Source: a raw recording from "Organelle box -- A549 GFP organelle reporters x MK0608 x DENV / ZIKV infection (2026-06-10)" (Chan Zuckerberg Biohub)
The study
Live human A549 lung adenocarcinoma cells carrying one GFP organelle marker and one mCherry virus reporter are imaged in 3D every 6 h by spinning-disk confocal, with or without dengue or Zika virus, and with the replication inhibitor MK-0608 or its solvent DMSO.

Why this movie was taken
It is one of 9 fields of the uninfected, DMSO control (well 08), to be compared with uninfected + MK-0608, dengue + DMSO and dengue + MK-0608. Top left: GFP-TOMM20 (mitochondrial outer membrane), maximum projection that may not span the whole cell depth. Top right: label-free phase, one plane. Bottom left: mCherry pAL40, a dengue infection sensor; from general knowledge, such sensors are anchored in the endoplasmic reticulum and enter the nucleus once cut by viral protease. Its projection is not stated. Bottom right: merge, GFP green, mCherry magenta. Four frames at 0, 6, 12 and 18 h after the first; 0.352 µm per pixel. Contrast is fixed, gamma 0.7; bright parts can saturate. Bleaching, drift and focus are uncorrected. Cells can move, divide or detach unseen between frames; fields may overlap.

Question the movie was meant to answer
Without virus or drug, what do the mitochondria, cells and sensor signal look like over 18 h, and does anything change?

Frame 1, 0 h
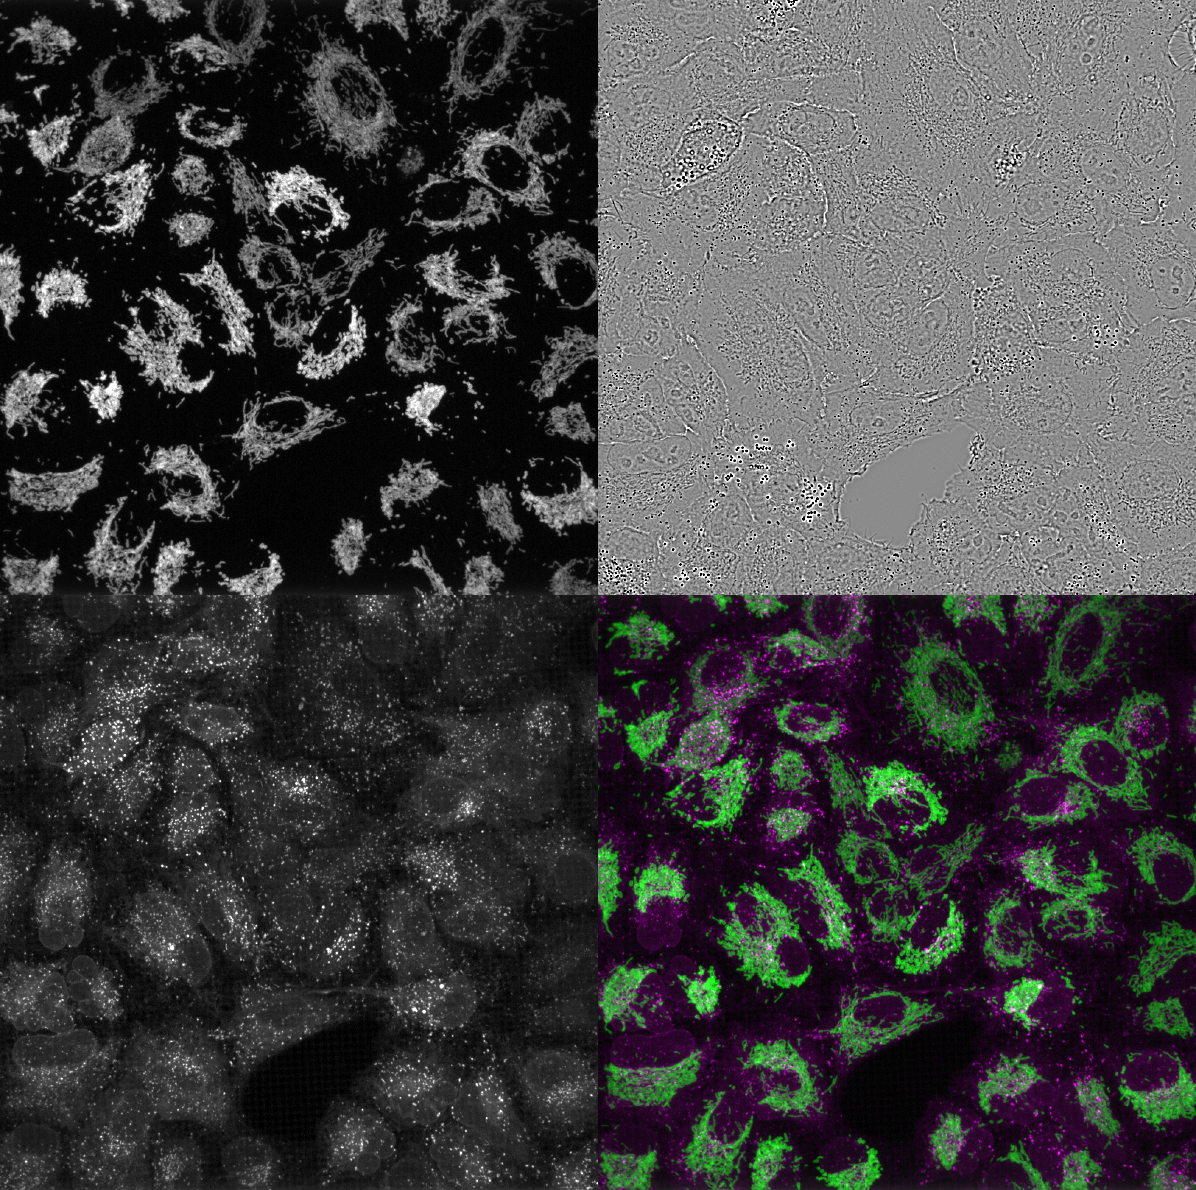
A549 cells, a lung epithelial cancer line, form a nearly closed sheet here, with one bare gap at its lower edge. GFP-TOMM20 sits in the outer mitochondrial membrane as a receptor of the import machinery, so it outlines organelles that motors distribute along microtubules and that fusion and fission continually remodel. The sensor should stay tethered at the ER until a dengue protease cuts it and frees mCherry to enter the nucleus; a similar ER-anchored reporter stayed out of nuclei in uninfected cells (PMC9640912). With neither virus nor drug, this well asks how much both readouts vary on their own.

The mitochondria look healthy: most cells hold dense tubular networks around the nucleus, often gathered into a cap on one side, with short separate pieces toward the periphery. A few cells have compact clumps. One clump in the lower left sits beside a nucleus divided into several lobes, so nuclear shape and limited space may confine it. GFP-TOMM20 brightness differs several-fold between neighbours, most likely from unequal expression.

The sensor is diffuse in the cytoplasm with many bright puncta, often clustered beside the nucleus. These are probably lysosomes, where mCherry can keep fluorescing (PMC3931630), though aggregates are possible. It also draws thin rims around many nuclei, as an ER protein should, because the nuclear envelope is continuous with the ER. The rims reveal that some nuclei are lobed or accompanied by micronuclei, probably from earlier faulty divisions in this aneuploid line. The faint, even signal inside them is the baseline, not cleavage. A few cells are packed with refractile granules, perhaps lipid droplets or vacuoles; one is also rich in sensor puncta, but others are not, so the granules and the puncta need not be the same compartment.

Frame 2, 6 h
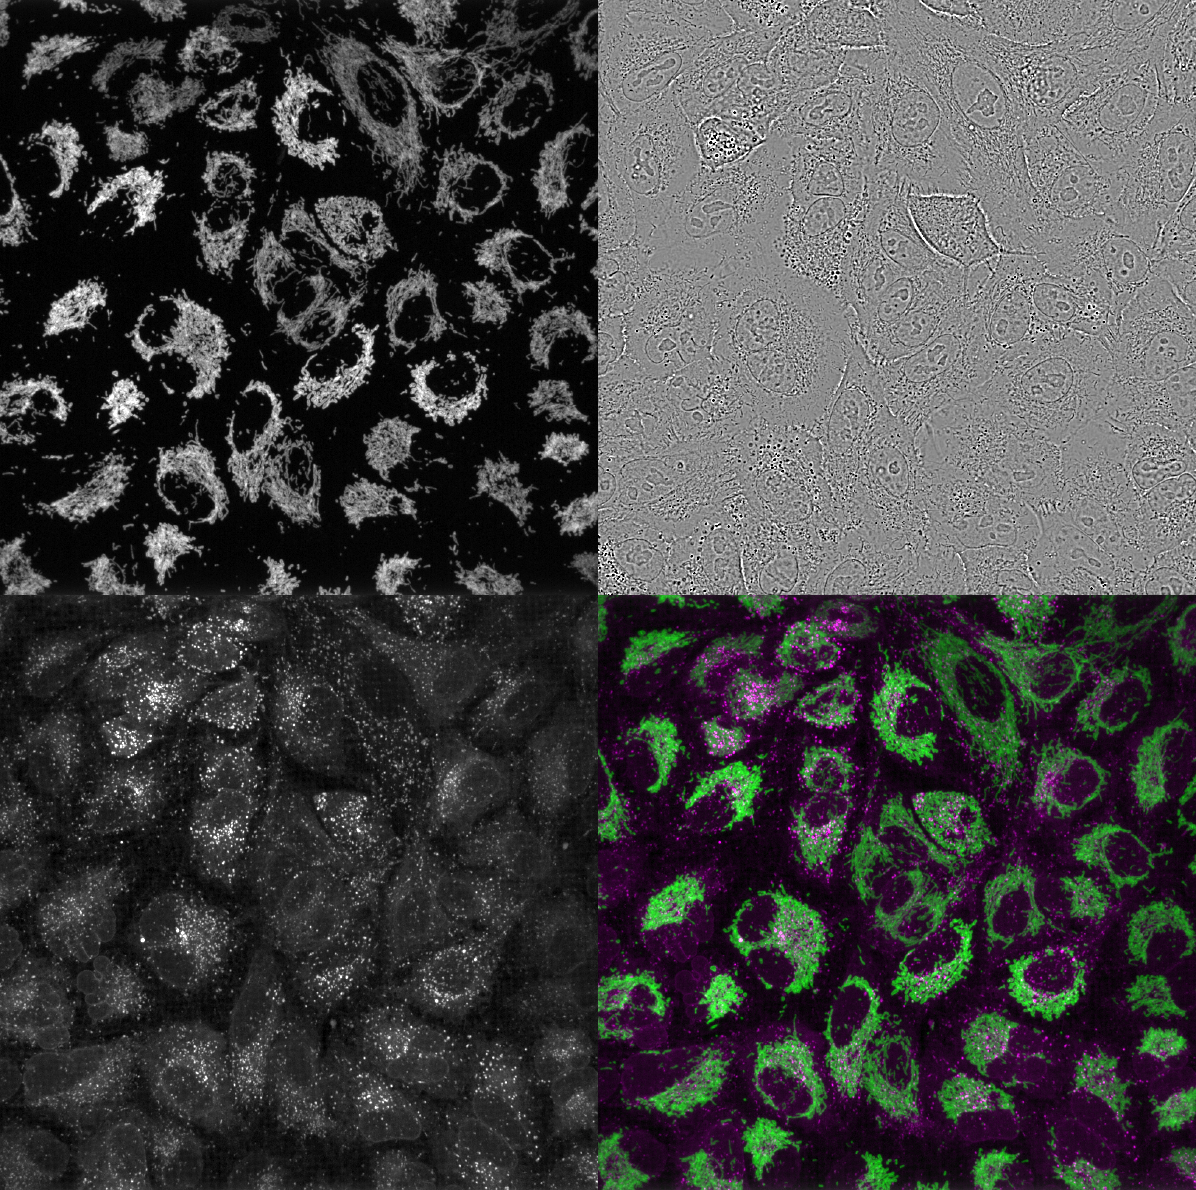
The sheet has closed its one bare gap: cells now occupy the space that was empty at 0 h, including two neighbours with long, tubular mitochondria. Edge cells freed from contact probably crawled and spread inward on actin-driven lamellipodia. The gap was about 55 µm long but only about 25 µm wide, so margins advancing from both long sides at about 2 µm per hour would be enough. Division could have contributed, but no mitosis is visible here.

The mitochondria moved with their cells and remain tubular in most, still gathered as rings or caps around nuclei. There is no general fragmentation, so DMSO, imaging and crowding are not visibly stressing them. The compact clump beside the many-lobed nucleus persists, so this arrangement is a lasting state of that cell. In the large central-left cell, the mitochondria wrap two clear zones, and phase shows two adjoining oval nuclei there, so the cell is probably binucleate.

One central cell now has sharp, refractile borders, with mitochondria and sensor puncta packed across its body. It has probably retracted and thickened, whether from crowding, early rounding or damage.

The sensor keeps its perinuclear puncta, weak diffuse signal and nuclear rims, with no clear shift into nuclei, as expected without viral protease. Nucleoli look crisper in phase, but a change in focal plane could explain that.

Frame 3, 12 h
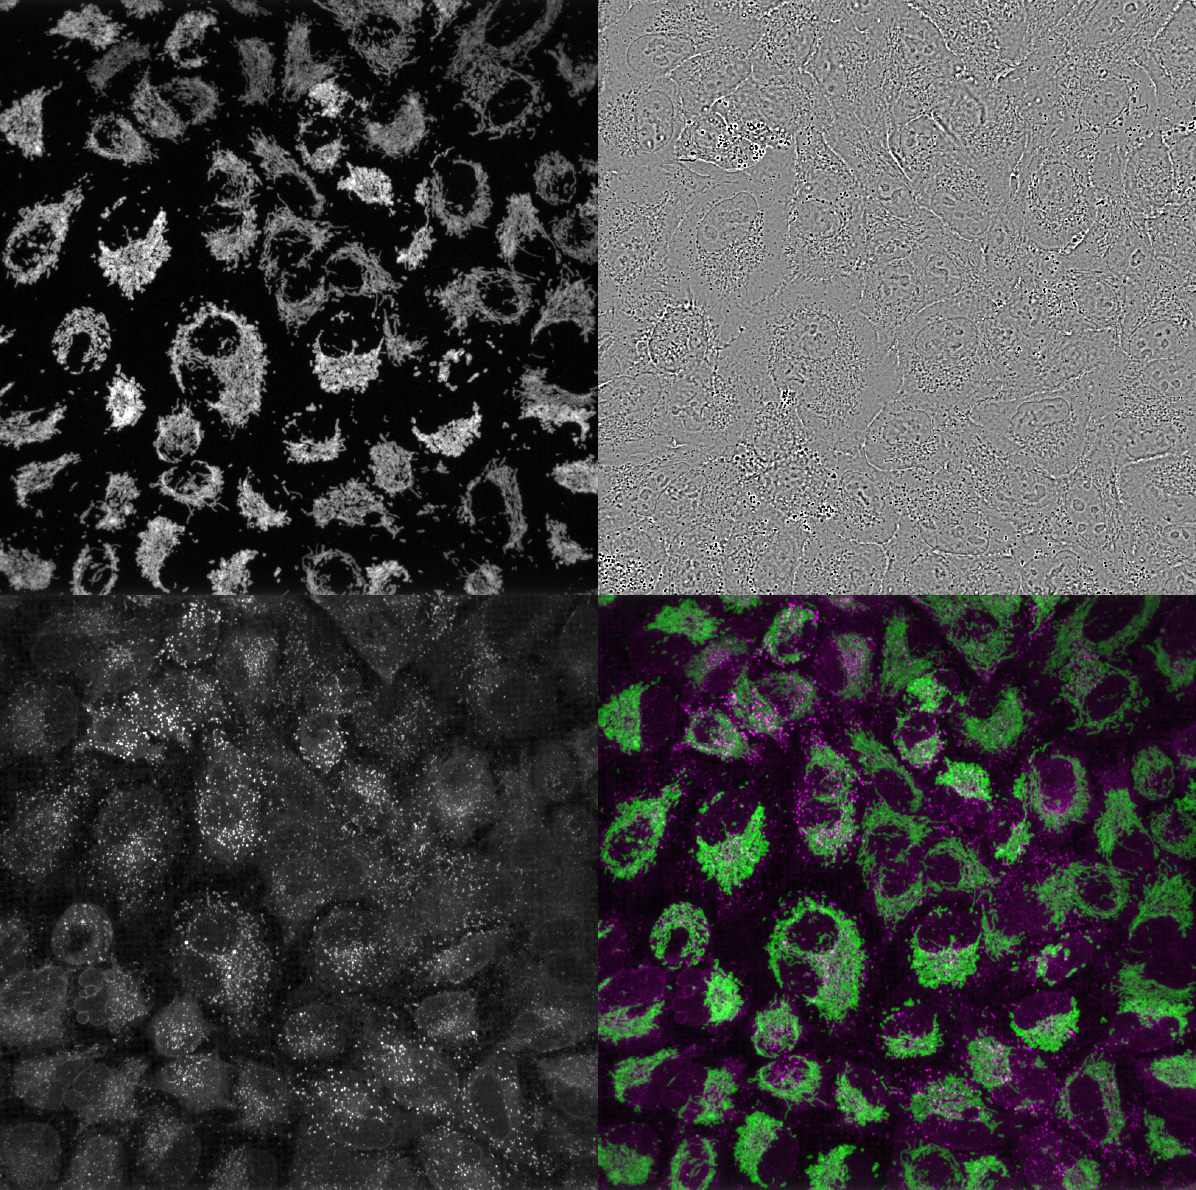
The sheet is still proliferating, and one cell on its left side is probably in mitosis. It has rounded up in phase, and its mitochondria are short pieces spread around an elongated clear zone. The sensor is also several-fold weaker in that core than in the surrounding cytoplasm and no longer draws a nuclear rim, as expected where chromosomes and spindle displace ER after the envelope breaks down. In other mammalian cells, CDK1 and Aurora A activate the fission protein DRP1 at mitosis, so mitochondria fragment and spread through the cytoplasm (reviewed in PMC12339001), which helps share them between daughters. Without a DNA marker, the stage is uncertain.

Other cells probably divided since 6 h. Near the lower left, where one cell had a single bean-shaped nucleus, two nuclei now lie side by side, each with its own sensor puncta on the outer side. Two small adjacent cells below the large central-left cell, with similarly bright sensor, may be another daughter pair. No division was captured, and neighbours moving together remains possible.

Most neighbours keep tubular caps or rings, although several brighter cells now hold shorter, grainier mitochondria. One on the right has only sparse, thick pieces, perhaps from local stress or from strong GFP-TOMM20 expression. The clump beside the many-lobed nucleus is still there, little changed.

The compact cell seen at 6 h is no longer recognizable, having respread, moved, divided or detached. The sensor keeps its cytoplasmic puncta, with no general nuclear entry.

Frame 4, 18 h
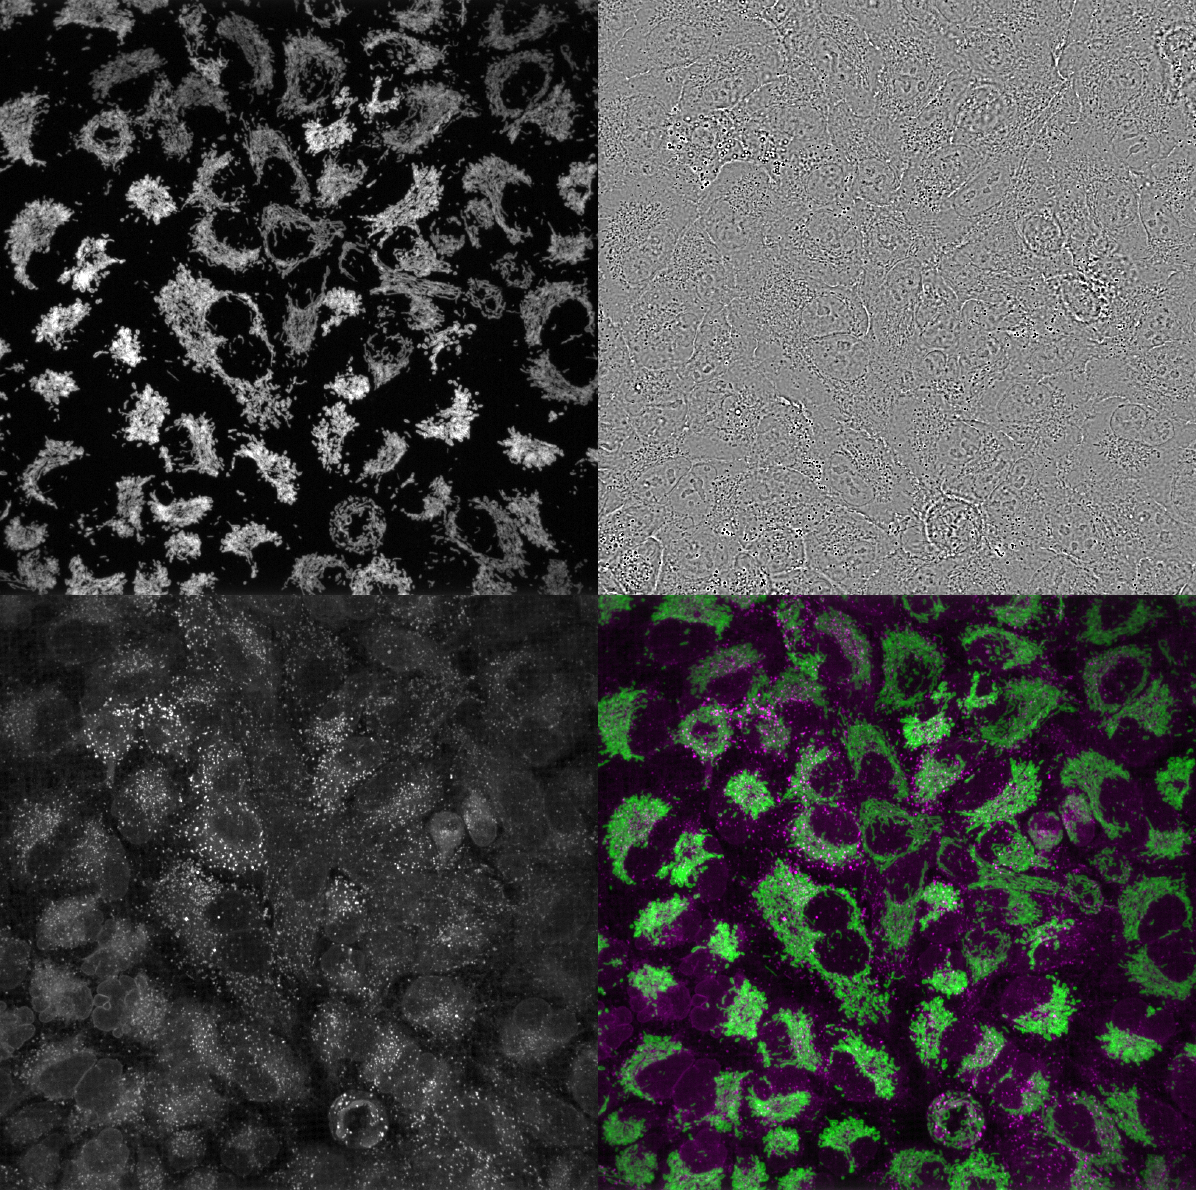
The sheet is still proliferating and getting more crowded: it holds roughly a fifth more separate mitochondrial masses than at 0 h. The probable mitotic cell from 12 h is no longer rounded, so it likely divided and respread, though its daughters cannot be identified. A lower cell has now rounded; its mitochondria ring a clear centre, and the sensor forms a bright shell around the same core, so it is probably in mitosis, with ER membranes pushed aside by spindle and chromosomes. To the right, two small adjoining cells with bright, smooth sensor signal may be new daughters. In one, the nucleus can be made out and is dimmer than its own cytoplasm, so the brightness reflects sensor amount or cell thickness, not cleavage.

Compact clumps of short, thick mitochondria are now common in the left and lower cells, and several sit against lobed nuclei outlined by the sensor. One of these clumps has looked the same since 0 h, so this form is not simply a late stress response. Crowding, GFP-TOMM20 load, nuclear shape, medium ageing or light stress could each contribute. Long tubules persist in many dimmer cells, so fragmentation is not general. The large central cell's mitochondria wrap two clear zones, and the sensor and phase show a boundary between them, so it still looks binucleate.

The sensor shows no widespread nuclear entry. Its puncta are about as numerous as at 0 h but carry roughly a fifth less total signal, through bleaching, turnover or focus. They remain dense where the refractile granules lie, now spread over two adjacent cells, which is compatible with a lysosomal or vacuolar location but does not identify it. Infected wells must be judged against this drifting baseline.

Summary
A549 cells form a living epithelial sheet that moves, fills space and proliferates, while motors and fusion–fission continually redistribute mitochondria. At 0 h the sheet had one bare gap, about 55 by 25 µm; by 6 h cells occupied it, probably by spreading. Rounded cells with mitochondria and sensor ringing a clear centre, most likely in mitosis, appeared at 12 h and again, elsewhere, at 18 h. Near the lower left, a cell with one bean-shaped nucleus at 0 and 6 h was replaced by two side-by-side nuclei at 12 and 18 h, probably a division. Separate mitochondrial masses rose by roughly a fifth over 18 h, and in two other fields of this well by about a fifth to a third. No division was captured directly.

GFP-TOMM20 showed mainly tubular perinuclear rings and caps at 0 and 6 h. Some bright cells held shorter, grainier mitochondria at 12 h, and compact clumps were common by 18 h in the left and lower cells. At least one clump, beside a many-lobed nucleus, was already there at 0 h, and long tubules persisted in many dimmer cells. The sensor stayed mainly as weak diffuse cytoplasmic signal, perinuclear puncta and thin rims around nuclei. The rims fit ER tethering, since the nuclear envelope is continuous with the ER, and they expose lobed nuclei and probable micronuclei in uninfected cells. No general nuclear entry was seen.

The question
The movie answers it largely for the sensor and partly for the mitochondria. Without virus or drug, the cells stay mostly attached and proliferate, most sensor signal remains outside nuclei in all four frames, and mitochondria are mainly perinuclear networks. The sensor baseline is well separated from infection: in one dengue + DMSO field, most nuclei were already filled by 6 h and grew brighter to 18 h, which never happens here. Something does change: the gap closes between 0 and 6 h, probable mitoses appear at 12 and 18 h, crowding rises, compact mitochondrial clumps look commoner by 18 h, and total puncta signal falls by about a fifth while their number holds. Bright, smooth small cells at 18 h could mislead, but where a nucleus is visible it is dimmer than its cytoplasm. Lobed nuclei were also present in an infected field before its nuclei filled, so they should not be read as a viral effect. Six-hour gaps, uncorrected focus, projection and no DNA marker prevent a firm rate or cause. DMSO's own effect cannot be judged without an untreated well.

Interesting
First, bright GFP-TOMM20 cells often look to have compact, short mitochondria, whereas dim cells keep long tubules, already partly so at 0 h. Several clumps also sit against lobed nuclei. Reporter load may promote clustering, nuclear shape may confine the organelles, or thicker cells may simply look brighter and denser. Confidence is low to moderate for the pattern, which rests on visual comparison, and low for the cause. Test: measure morphology against expression and nuclear shape in 3D, and compare untagged cells stained for mitochondria.

Second, the sensor puncta are probably a lysosomal pool that viral protease cannot release: in the dengue field they remain after the diffuse signal has moved into nuclei, and mCherry is known to keep fluorescing in lysosomes (PMC3931630). A granule-packed cell near the upper left, whose granules later spread over two adjacent cells, carries about five to seven times the average puncta density in all four frames. Other granule-rich cells at 0 h do not, so granules alone do not predict puncta. The compartment is uncertain. Test: LysoTracker or LAMP1, a lipid dye, and lysosomal inhibition.

Third, nuclear abnormality is part of the uninfected baseline. The large central-left cell shows two adjoining nuclei at 6, 12 and 18 h, and one smaller cell keeps a grape-like, many-lobed nucleus from 0 to 18 h. Failed cytokinesis and chromosome mis-segregation are likely origins, but neither was seen. Confidence is fairly high for the shapes, low on their origin. Test: a DNA and lamin stain, with imaging every few minutes through division.

